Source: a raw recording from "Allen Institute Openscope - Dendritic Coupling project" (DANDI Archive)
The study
Awake head-fixed mice, free to run on a wheel, watched Gabor-patch sequences or natural movies whose learned patterns were violated in later sessions, while a dual-beam two-photon mesoscope recorded two depths of visual cortex at once. The project asks how apical dendrites and cell bodies of pyramidal neurons are coupled when input does or does not match prediction.

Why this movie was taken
It is one of many recordings, not chosen for what it shows, and may be uneventful. Male mouse 635489 (Cux2-CreERT2;Camk2a-tTA;Ai93, 160 days old), lateromedial visual area; GCaMP6f in layer 2/3 pyramidal neurons, brighter when calcium rises with activity. Left: nominal depth 48 µm, aimed at apical dendrites (may include upper somata). Right: 192 µm, aimed at cell bodies. Contrast is fixed but set separately per panel; a bright cell can ghost at the same spot in the other panel. Motion-corrected and denoised; 9.5 Hz, 3 raw frames averaged per frame; 160 frames, 0 to 50.18 s; scale not recorded. Movies: 'flower' reversed then forward 0.8-9.8 s; 'flower' forward then reversed 10.8-19.8 s; 'worms' forward then reversed 20.8-29.8 s; 'flower' forward 30.8-39.8 s; 'worms' reversed then forward 40.8-49.8 s; blank screen for 1 s between. Running speed 0 throughout.

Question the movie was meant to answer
Does calcium activity change in either plane during forward or reversed movies, where and when, and do the two planes change together?

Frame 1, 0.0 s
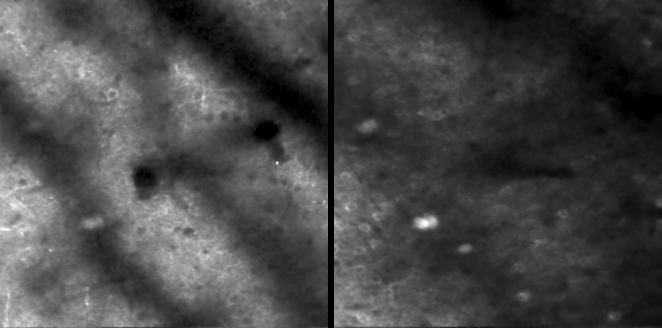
This is layer 2/3 of a higher visual area, where pyramidal neurons combine two streams of input. Feedforward visual drive arrives largely near the cell bodies and basal dendrites, while much feedback, thought to carry context or prediction, lands on apical tufts in layer 1. Spikes and dendritic events both let calcium in, and GCaMP6f reports it. The experiment asks whether tufts and somata respond together when a familiar film runs forward or backward.

The shallow plane holds a dense felt of fine neurites, with a few short bright processes, probably dendrites, and one ring-shaped cell that is likely an upper soma. Blood vessels, which carry no indicator, cross it as dark bands and round profiles, and probably shade the tissue below. In the deeper plane, many somata are dim rings because GCaMP stays out of their nuclei. A few are bright and filled, which could mean strong activity or indicator that has entered the nucleus in overexpressing cells; one frame cannot separate these. The brightest pair reappears at the matching spot in the shallow plane, so that copy is probably a ghost, not a tuft.

The first film has not begun and the mouse is still, so this serves as a provisional baseline.

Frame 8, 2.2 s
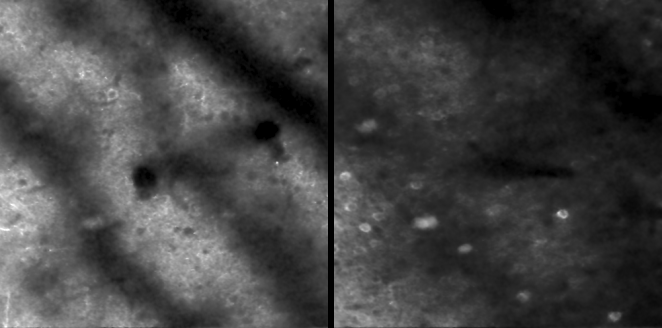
Deeper neurons are already active before the film starts, and a new sparse set joins about a second into it. Between 0.3 and 0.6 s, with the screen still blank, at least three separate deep somata brighten, and three more that begin rising by 0.6 s peak at 0.9 s, too early to owe much to an image that appeared at 0.8 s. This is spontaneous firing. Two ring-shaped somata far apart then light up between 1.6 and 1.9 s, and by 2.2 s a third near the first, plus a fainter one, has brightened. GCaMP6f rises within a few hundred milliseconds of spiking, so this lag argues against a simple film-onset response. These cells may prefer particular film content, or simply continue the spontaneous activity; one presentation cannot tell.

The brightest deep pair dims steadily from the start, losing nearly half its signal above background, and its copy in the shallow plane fades with it. This supports the ghost reading and suggests much of its brightness was decaying calcium, not just excess indicator.

In the shallow plane, the upper soma rises slightly near 1.3 s and settles. Nothing there matches the deep events at 1.9 s, so the planes are not changing together here.

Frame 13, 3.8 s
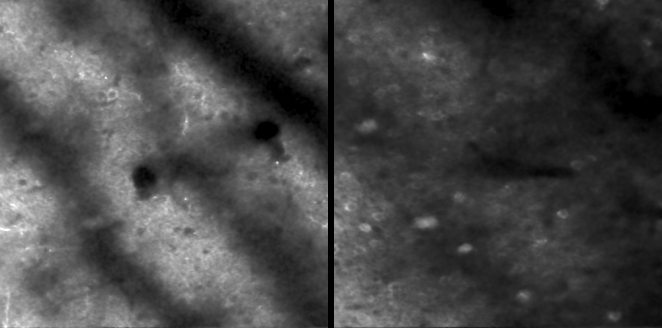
Activity is passing from one small group of deeper neurons to another as the reversed flower film runs. The early responders go quiet first: the ring-shaped soma far from the others fades sharply by 2.5 s, and its distant partner fades by 2.8 s. Meanwhile a neighbour of that partner peaks at 2.8 s, probably after a short burst of spikes, and has lost half its rise about 0.6 s later as calcium is cleared, so each transient marks a brief episode. By 3.8 s a compact spot and a few faint somata elsewhere have brightened.

The shallow plane now changes too: a short, thin process lights up at 3.8 s, probably a dendritic segment. It coincides with the new deep signals but does not lie over the bright spot, so it is unlikely to be that spot's ghost. Shared input, a dendrite of an active cell or coincidence could each explain the timing.

The bright pair keeps dimming, losing about a quarter of its remaining signal in this interval. Much of that remainder is therefore still calcium being cleared, several times more slowly than in ordinary somata, probably because heavy indicator binds it or because the cells still spike at a low rate.

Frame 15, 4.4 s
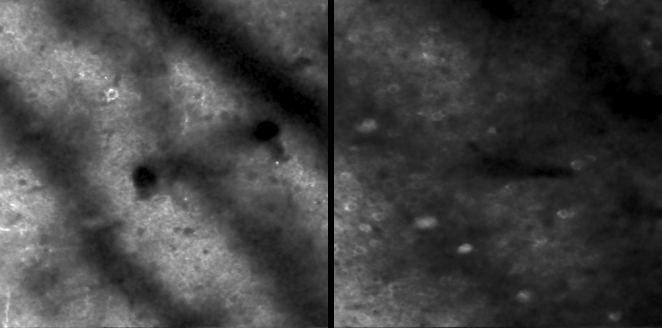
Activity has now reached a cell body in the shallow plane. The ring-shaped cell, probably an upper layer 2/3 pyramidal neuron, brightens from 4.1 to 4.4 s around its dark nucleus, most likely because spikes opened voltage-gated calcium channels. No deep soma is bright at the matching spot, so a ghost is unlikely. This is somatic calcium and says nothing about tuft drive. The dendrite-like segment that lit up at 3.8 s has largely faded by 4.4 s, so its calcium event was brief and ended as this soma was rising.

The deeper plane keeps changing its active members while the reversed film continues. The compact spot and a soma in the bright neuropil lose calcium by 4.4 s, while a few ring-shaped somata elsewhere brighten. One filled soma also brightens slightly, suggesting that such cells can still respond despite high baseline fluorescence.

Both planes change, but in different cells with mixed directions; shared film drive or coincidence could explain the overlap.

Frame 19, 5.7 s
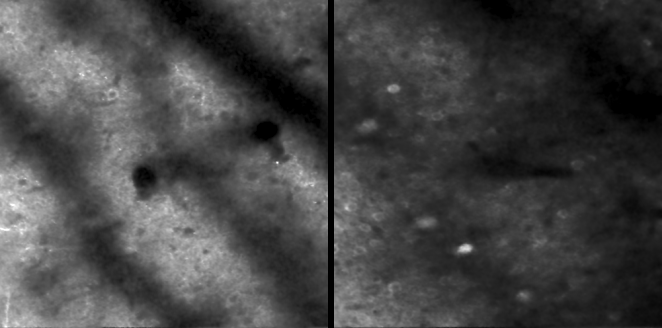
Deeper neurons keep taking turns as the first film runs on, now possibly past its turn from reversed to forward, which would come near 5.3 s if halfway. One soma that was a dim ring at 4.7 s brightens by 5.0 s, peaks near 5.4 s and has begun to decline by 5.7 s. Such a fast rise probably reflects a burst of spikes, and it started before the likely turn. Its previously dark nucleus fills in with the rest of the cell, through cytoplasmic signal from above and below the nucleus or some indicator inside it. A filled look can therefore accompany activity and need not mean overexpression.

A second soma, filled and bright already, jumps at 5.7 s, so its high baseline has not stopped it responding. Meanwhile several ring-shaped somata that were active at 4.4 s lose calcium, most of it by 5.0 s.

In the shallow plane, the upper soma falls quickly to a dim ring by about 5.0 s, and no clear rise in neurites accompanies the two deep events. Local tuft calcium could still be too weak to see within the dense neuropil.

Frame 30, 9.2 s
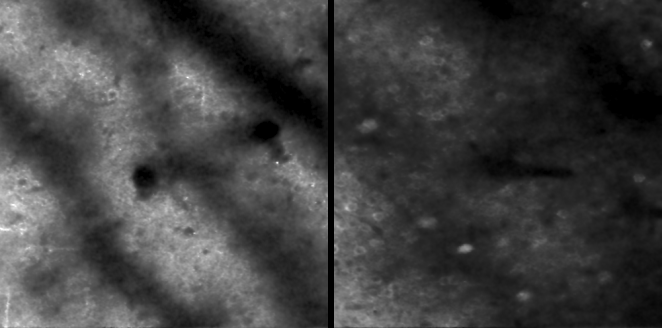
Sparse deeper neurons keep swapping in and out, with a brief cluster of responses at 8.5 s. First, the calcium in both responders at 5.7 s clears: one soma returns to a dim ring by 6.3 s, and the brighter filled one settles by about 6.9 s, perhaps because its calcium load or indicator level is higher. A soma low in the neuropil fires meanwhile, at 6.0 s. Then, between 7.9 and 8.8 s, several separate somata brighten. Most have dimmed by 9.2 s, while one near the vessel-shaded edge stays active. Film content, probably now running forward, could recruit them together, but one presentation cannot exclude spontaneous firing.

In the shallow plane, a short process lights from 8.2 s, peaks at 8.5 s and fades by 9.2 s. It lies almost over one of the active deep somata and follows the same time course. It is thin and extends well beyond that soma, and it brightens about three times more than the ghost such a cell should leave, so it is probably a real neurite. It could be a dendrite of that cell or of another neuron sharing its input. This is the first close match in time and place between the planes.

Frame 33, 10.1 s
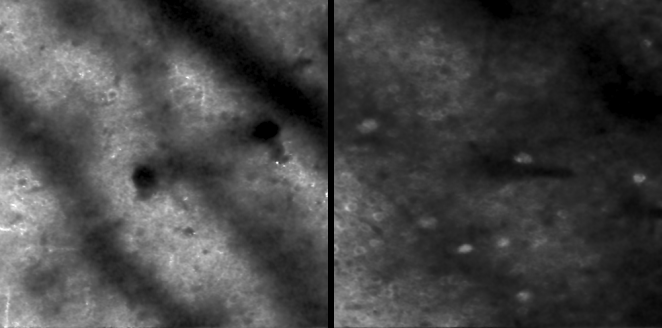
A new set of deeper neurons fires just as the first film gives way to the blank screen at 9.8 s. A soma beside the deep vessel begins to brighten at 9.8 s and is strongly lit by 10.1 s. Another near the vessel-shaded side jumps within that last step, and a third, beside the filled soma that fired at 5.7 s, also rises. Their near-synchrony suggests a shared drive, perhaps the loss of the image, since some visual cortical neurons respond to stimulus offset. The first cell's early start leaves the film's last scenes, or chance, possible; the next film endings can test this.

Meanwhile the neuron still active at 9.2 s loses calcium, so activity is changing hands rather than rising everywhere.

The neuron on the vessel-shaded side is the one that fired beneath the shallow process at 8.5 s. It now reaches almost the same calcium level, yet that process stays near baseline. The process is therefore not its ghost, and if it is its dendrite, the two are not coupled every time. Elsewhere in the shallow plane, a small punctum at the tissue's edge brightens at 10.1 s, probably a piece of neurite without a deep match. The upper soma stays quiet.

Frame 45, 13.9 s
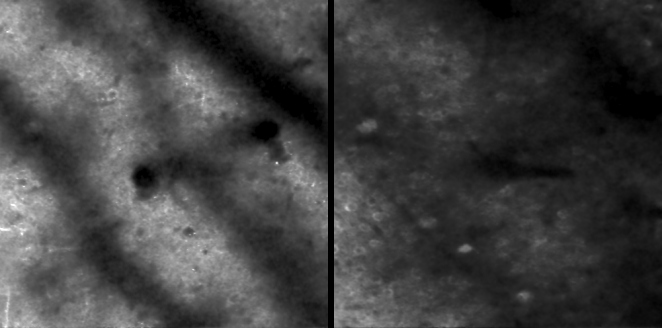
The three deeper neurons active during the blank screen fall silent one after another, and the second film, flower running forward, has so far recruited only a few replacements. The soma near the vessel-shaded side loses most of its calcium by 10.7 s. The one beside the filled soma stays strong until then and fades by 11.4 s, while the cell beside the deep vessel is still lit at 11.4 s and dim by 12.0 s. These unequal durations suggest each cell fired for a different time, so any shared offset drive was not a uniform volley.

After the film starts at 10.8 s, one distant deep soma flashes at 11.4 s and is gone by 12.0 s. At 12.0 to 12.3 s two somata low in the bright neuropil, one cut by the field edge, rise clearly and clear over about a second. Their lag of more than a second again argues against a simple onset response. By 13.9 s mostly the filled cells remain bright and steady, consistent with high baseline indicator.

In the shallow plane, the edge punctum clears and the upper soma stays quiet. Chance or film content could explain how few cells are active now.

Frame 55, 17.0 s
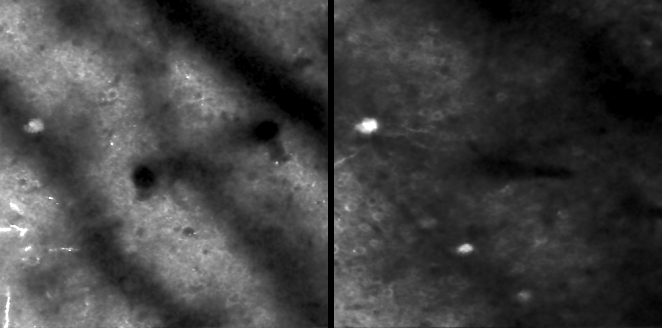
The first clear event spanning both planes arrives at 17.0 s, probably after this clip has turned to reversed if it turns halfway, near 15.3 s. A second pair of filled deep somata, not the one that was brightest at the start, begins rising at 16.4 s and then surges; thin dendrites light beside it and another process lights at the tissue edge. Strong spiking probably drove calcium into soma and dendrites together. A separate filled soma also jumps, while other filled cells, including the first pair, stay steady, so this is selective.

In the shallow plane, the copy of this pair is still probably a ghost, but several branched neurites lower along the same edge brighten without matching deep structures, as does a single punctum just inside them that starts rising with the pair at 16.4 s. These are probably real dendrites, perhaps a tuft of a pair cell carrying backpropagating spikes or a local dendritic calcium event. No link to the soma is visible, so shared input to different cells remains possible.

Earlier, three other deep somata fired between 14.5 and 15.5 s, around the likely turn, and two had faded by 16.1 s. This ends the lull and weakens the idea that forward playback suppresses these cells.

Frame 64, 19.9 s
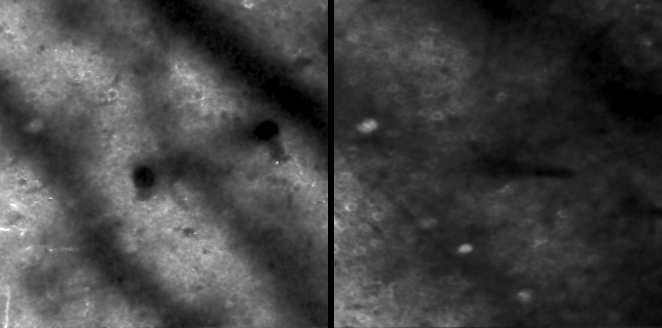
The event that spanned both planes now winds down as the cells clear their calcium, thin dendrites ahead of cell bodies. The deep dendrites near the pair are almost invisible by 17.7 s, while the pair takes about 1.3 s to lose half its rise and is still dimming at 19.9 s; the filled soma levels off by about 18.9 s. Thin processes have much membrane relative to their volume, so pumps can empty them sooner, and somata are slower than dendrites in other visual cortical pyramidal cells too (PMC6974354). High indicator levels probably slow these somata further. The pair's shallow copy fades in step with it, again fitting a ghost.

The shallow neurites at the tissue edge lose most of their signal by 18.0 s but stay faintly visible. Both planes therefore decay over a similar period, which fits a linked event without proving one cell.

A small deep ring-shaped soma flashes at 18.6 s. A shallow structure beyond the large vessel, perhaps an upper soma cut by the field edge, begins to light then and peaks at 18.9 s. It has no bright deep match, and it has lost most of its rise by 19.9 s.

The film ended only 0.1 s ago, too recently to test the offset idea.

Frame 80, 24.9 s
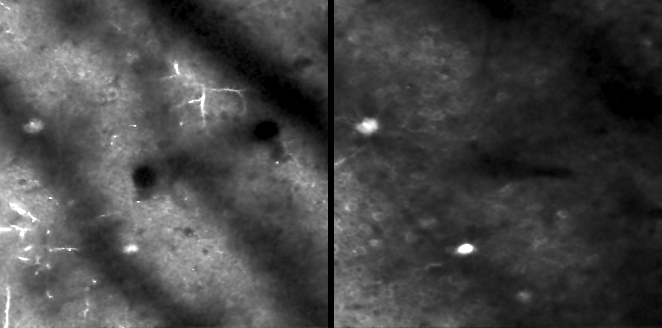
The same small ensemble fires again, in sequence, and this time much more of its dendrite carries calcium. The filled soma of 17.0 s leads, climbing from 24.0 s and already bright at 24.3 s with the first shallow edge neurites, while the deep pair stays flat until 24.6 s and then surges. At 17.0 s the pair led, so no fixed cell starts these bursts. By 24.9 s fine dendrites light around the pair and the edge neurites flare. A separate branched arbor beside the large shallow vessel, only faintly raised since about 21.8 s, also lights along several branches. It has no deep match, so it is a real dendrite, whereas the spots matching the pair and filled soma are probably ghosts.

This repeat makes chance pairing of the planes less likely. Backpropagating spikes, dendritic spikes or a shared input could each fill these branches. Because the film is now worms, probably not yet reversed, specific film content explains the event less well than internally generated bursting.

Most ordinary somata stay dim. One that fired at 1.9 s in the first film fires again at 22.1 s, and one above the pair at 23.7 s. None of the three cells active at the first film's end is lit by 20.8 s, although another low in the neuropil is, which weakens the offset idea.

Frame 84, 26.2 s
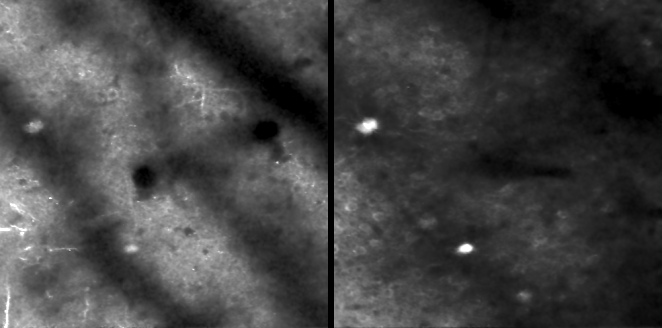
The ensemble is now clearing calcium in both planes, and its compartments clear at different rates. Signal holds or climbs slightly until 25.2 s, when the second member of the deep pair catches up. The shallow arbor beside the large vessel then drops abruptly by 25.6 s and is a faint outline by 26.2 s. Fine deep dendrites near the pair fade alongside it, while the pair and filled soma stay bright. This repeats the earlier order of thin dendrites before somata, supporting faster clearance from small volumes.

At the shallow edge, small puncta vanish by about 25.6 s, but the thickest processes remain bright. Larger calibre, more indicator or continued activity could sustain them, and display saturation may hide early decay.

If the worms film reverses halfway, near 25.3 s, the decline begins about then. However, the burst started earlier and no new group visibly fires afterward, so ordinary recovery explains this better than a response to reversal.

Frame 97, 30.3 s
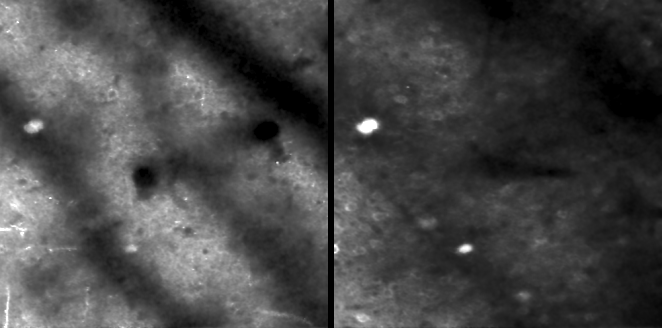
The ensemble fires again, this time without its shallow arbor. The deep pair dims until about 27.1 s, rises slightly by 27.8 s and then surges between 28.7 and 29.4 s, probably because new spikes reload calcium before the last load clears. The filled soma reverses its decline at the same moment, and thin processes light below the pair. In the shallow plane, the tissue-edge neurites flare again at 29.0 to 29.4 s, almost as strongly as at 24.9 s, beyond anything a ghost of the pair could explain. Only the arbor beside the large vessel stays faint. The ensemble can therefore come apart, and the arbor is probably not simply driven by the pair or the filled soma.

The pair that was brightest at the start also fires, alone, at 27.8 s, so it had been silent rather than lost. A deep soma beside another filled cell flashes at 28.4 to 29.0 s and clears.

By 30.3 s, half a second after the film ends, three other deep somata brighten, as does a shallow neurite without a deep match. This revives the offset idea, but these cells differ from those at 10.1 s, so coincidence remains possible.

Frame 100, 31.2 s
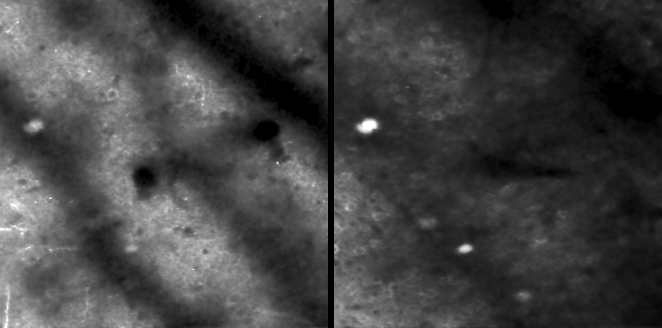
The deeper neurons that lit at the end of the worms film are clearing their calcium, and they do so at different times. The soma low in the bright neuropil peaks at 30.3 s and falls from 30.6 s, still during the blank screen, so the new film cannot have ended its activity. The ring-shaped soma above the pair and the cell cut by the tissue edge keep gaining until 30.6 s, then fade sharply by 30.9 s and are nearly dim by 31.2 s. All three begin within half a second of the film's end, and such brief transients fit a short burst of spikes in each cell, whether triggered by image loss or spontaneous.

In the shallow plane, the thin neurite far from the pair also peaks at 30.6 s and has lost much of its calcium by 30.9 s. It therefore rises and decays alongside these somata, but without a visible connection this could be shared input or coincidence. The pair dims modestly and its ghost follows.

Flower forward began at 30.8 s. No new cells or dendrites are clearly recruited by 31.2 s, so any response to film onset is weak, delayed or absent here.

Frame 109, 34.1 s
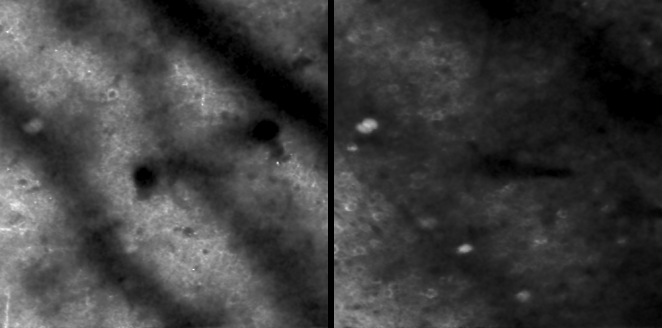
A scattered set of deeper neurons fires in two overlapping waves, about two seconds into the forward flower film. By 32.8 s a soma in the lower neuropil, two toward the vessel-shaded side and one at the field edge have brightened. The first dims sharply by 33.1 s, while both of the shaded pair still gain. At 33.5 s a soma below the bright pair, one beside the deep vessel and a ring-shaped cell low in the neuropil peak together. Most of these signals have gone or fallen sharply by 34.1 s, consistent with short spike bursts.

The two-second lag fits film content better than onset, yet the earlier forward presentation recruited only a pair of different cells, near 12.3 s. Content alone therefore does not recruit them reliably; internal state or chance may contribute.

In the shallow plane, one short neurite at the tissue edge rises at 33.1 s, peaks with the second wave at 33.5 s and is gone by 34.1 s. Nothing bright lies beneath it, so it is a real process that shares the wave's timing. The neurites that flared with the ensemble stay faint, and the pair and filled soma dim gradually, showing that this sparse activity can occur without the ensemble.

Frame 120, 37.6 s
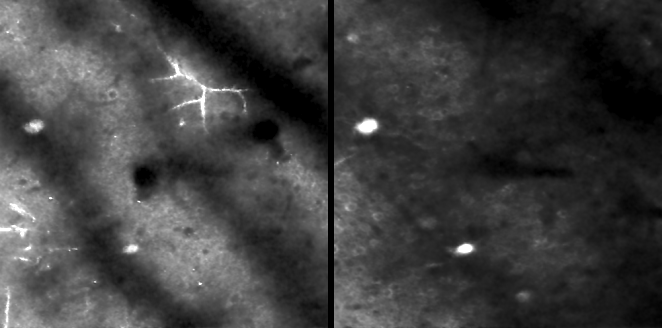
The sparse ensemble fires together again, with its arbor for the second time, filling dendrites with calcium in both planes. The deep pair and the filled soma begin to rise by 36.6 to 36.9 s. The arbor beside the large vessel follows abruptly at 37.2 s, and by 37.6 s it is bright along most of its visible branches, thin processes light near both deep somata and the shallow tissue-edge neurites flare. So many branches at once fits a dendrite-wide calcium entry, from backpropagating spikes or a dendritic spike. The spots matching the pair and filled soma are probably ghosts, but the arbor has no deep match.

The arbor was also faintly raised from 34.4 to 35.7 s, while the pair stayed low. That rise had nearly subsided by 36.3 s, about a second before the burst, so it looks like a separate weak event, perhaps firing of the arbor's own unseen soma, more than a build-up.

Most ring-shaped somata stay quiet at the surge; one below the pair flashed alone at 34.7 s. This burst comes well into forward flower, unlike the previous ones in worms, so shared internal drive or unusual excitability explains the repeats better than specific content.

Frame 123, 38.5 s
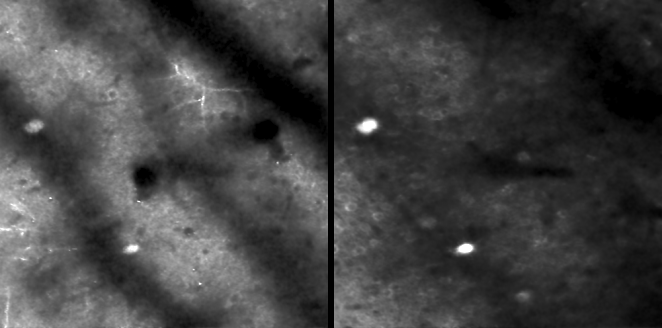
The ensemble is clearing calcium in both planes, and the arbor beside the large vessel shows clearance differing within one dendrite. It still holds most of its signal at 37.9 s, then drops by 38.2 s. Its thin outer branches and curved tip become faint, while thicker segments near the branch points stay visible at 38.5 s. This fits faster calcium removal from small volumes, although thicker segments also contain more indicator, so they would stay visible longer anyway.

The deep processes near the pair and filled soma fade over the same interval, and the shallow tissue-edge neurites dim without vanishing. The somata stay bright, but the pair's less saturated ghost weakens, so the pair is probably losing calcium already. Dendrites have now emptied before somata after each of the four ensemble bursts.

Separately, the deep soma beside the vessel brightens at 37.9 s, holds at 38.2 s and fades by 38.5 s. It fires as the arbor falls, so it is unlikely to be driving it.

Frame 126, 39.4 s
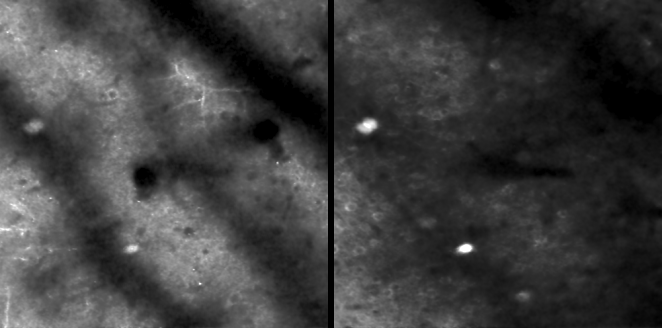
The ensemble has moved from its fast decline into slow recovery. The deep pair falls below display saturation, so its two cells separate again by 39.4 s, and the filled soma shrinks slightly as its dim rim fades. The shallow copies of both weaken with them, as ghosts would. The arbor beside the large vessel loses signal only slowly after its abrupt drop. Pumps have probably removed most of its calcium load, leaving a small residue or resting indicator.

Other neurons fire independently of this. In the shallow plane, a structure beyond the large vessel, cut by the field edge, flashes at 38.8 s and is nearly gone by 39.4 s. It is probably the one that lit at 18.9 s, again without a bright deep match.

One deep soma, high in the field, brightens at 39.4 s. Forward flower has not yet ended, so image loss cannot have triggered it, and a similar signal at 39.8 s would be weak evidence for an offset response.

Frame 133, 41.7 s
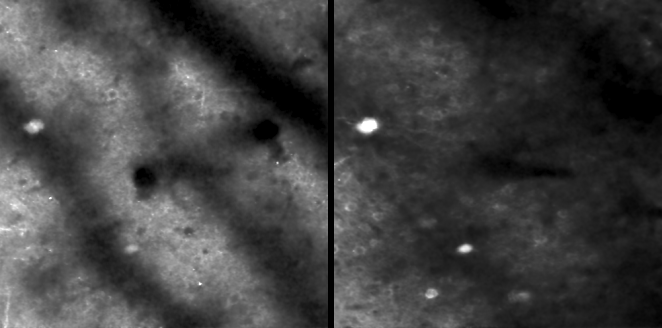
The deep pair fires again at 41.7 s while the rest of its ensemble goes on clearing calcium. Its surge comes about 0.9 s into worms, with thin processes lit beside it, yet the filled soma keeps dimming and the shallow edge neurites do not flare. One shallow structure does follow: the single punctum just inside those neurites, which also rose with the pair in earlier bursts. It brightens by 41.7 s with nothing bright beneath it, so it may be a piece of a pair cell's dendrite. The arbor beside the large vessel is nearly at its faintest, so, as near 29 s, the pair bursts without it, and the two are probably different cells only sometimes recruited together.

The arbor's residue included calcium as well as resting indicator. It brightens slightly to 40.4 s, then falls by 41.3 s.

During the blank, a ring-shaped soma above the filled one fires at 40.1 s and is nearly dark by 41.0 s. The cell beside the deep vessel also brightens modestly, as it did after the first film, but it has fired mid-film too, so this supports an offset response only weakly. A lower soma rises from 41.3 s as worms plays.

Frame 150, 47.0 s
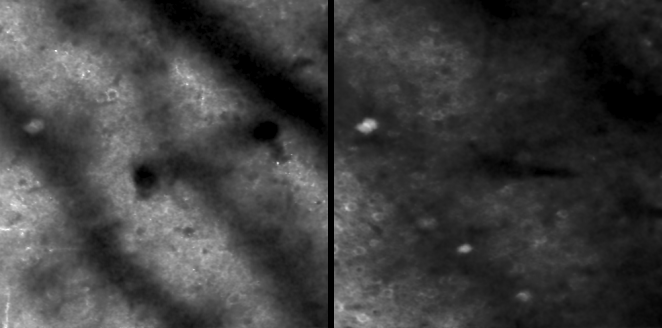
The bright pair spends this interval unloading calcium without a visible new surge. It stays saturated to about 43.6 s, then dims until its two cells separate by 45.1 s, and is still falling at 47.0 s as its shallow ghost follows. The shallow punctum that rose with it stays bright to about 42.9 s and is near baseline by 44.5 s, well ahead of the somata, as expected for a thin process. Slow recovery in the pair could reflect heavy indicator buffering calcium, or continued low-rate spiking. The filled soma loses signal mostly by about 44 s and then nearly levels off, probably close to its resting indicator level.

Sparse firing continues elsewhere. The lower ordinary soma, bright at 41.7 s, has lost most of its rise by 42.6 s, and two more deep somata, above and below the pair, flash at 42.3 s. The deep soma beside the vessel is lit at 45.1 s and gone by 46.1 s. If worms turns forward halfway, near 45.3 s, this cell was active before the turn, so reversal did not trigger it. By 47.0 s a soma low in the bright neuropil brightens.

In the shallow plane, the upper ring-shaped soma stays dim and no dendrites flare: the turn recruits no visible ensemble event.

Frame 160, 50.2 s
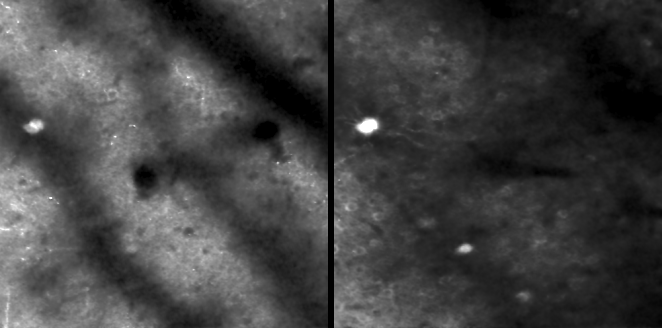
The deep pair fires again as the last film closes, and its soma and thin dendrites load calcium together. The pair reaches its minimum near 48.0 s, is already climbing by 48.6 s, surges by 49.2 s as branches stand out around it, and saturates by 49.5 s. The fine process visible at 48.6 s therefore does not clearly lead the soma, so nothing here favours a dendritic start. The surge precedes the film's end at 49.8 s, so image loss did not start it.

In the shallow plane, the punctum that follows the pair lights with it by 49.2 s, while the edge neurites brighten only weakly and the arbor stays dark. More puncta light between the vessels by 50.2 s, probably neurite fragments, as the filled soma begins to rise, and the pair's copy again follows as a ghost. Recruitment therefore looks partial.

Elsewhere, one deep soma flashes at 48.0 s and clears by about 48.9 s, and the shallow structure cut by the field edge flashes for a third time, at 48.9 s.

Across the movie, the planes changed together mainly during a few ensemble bursts, with no consistent link to playback direction.

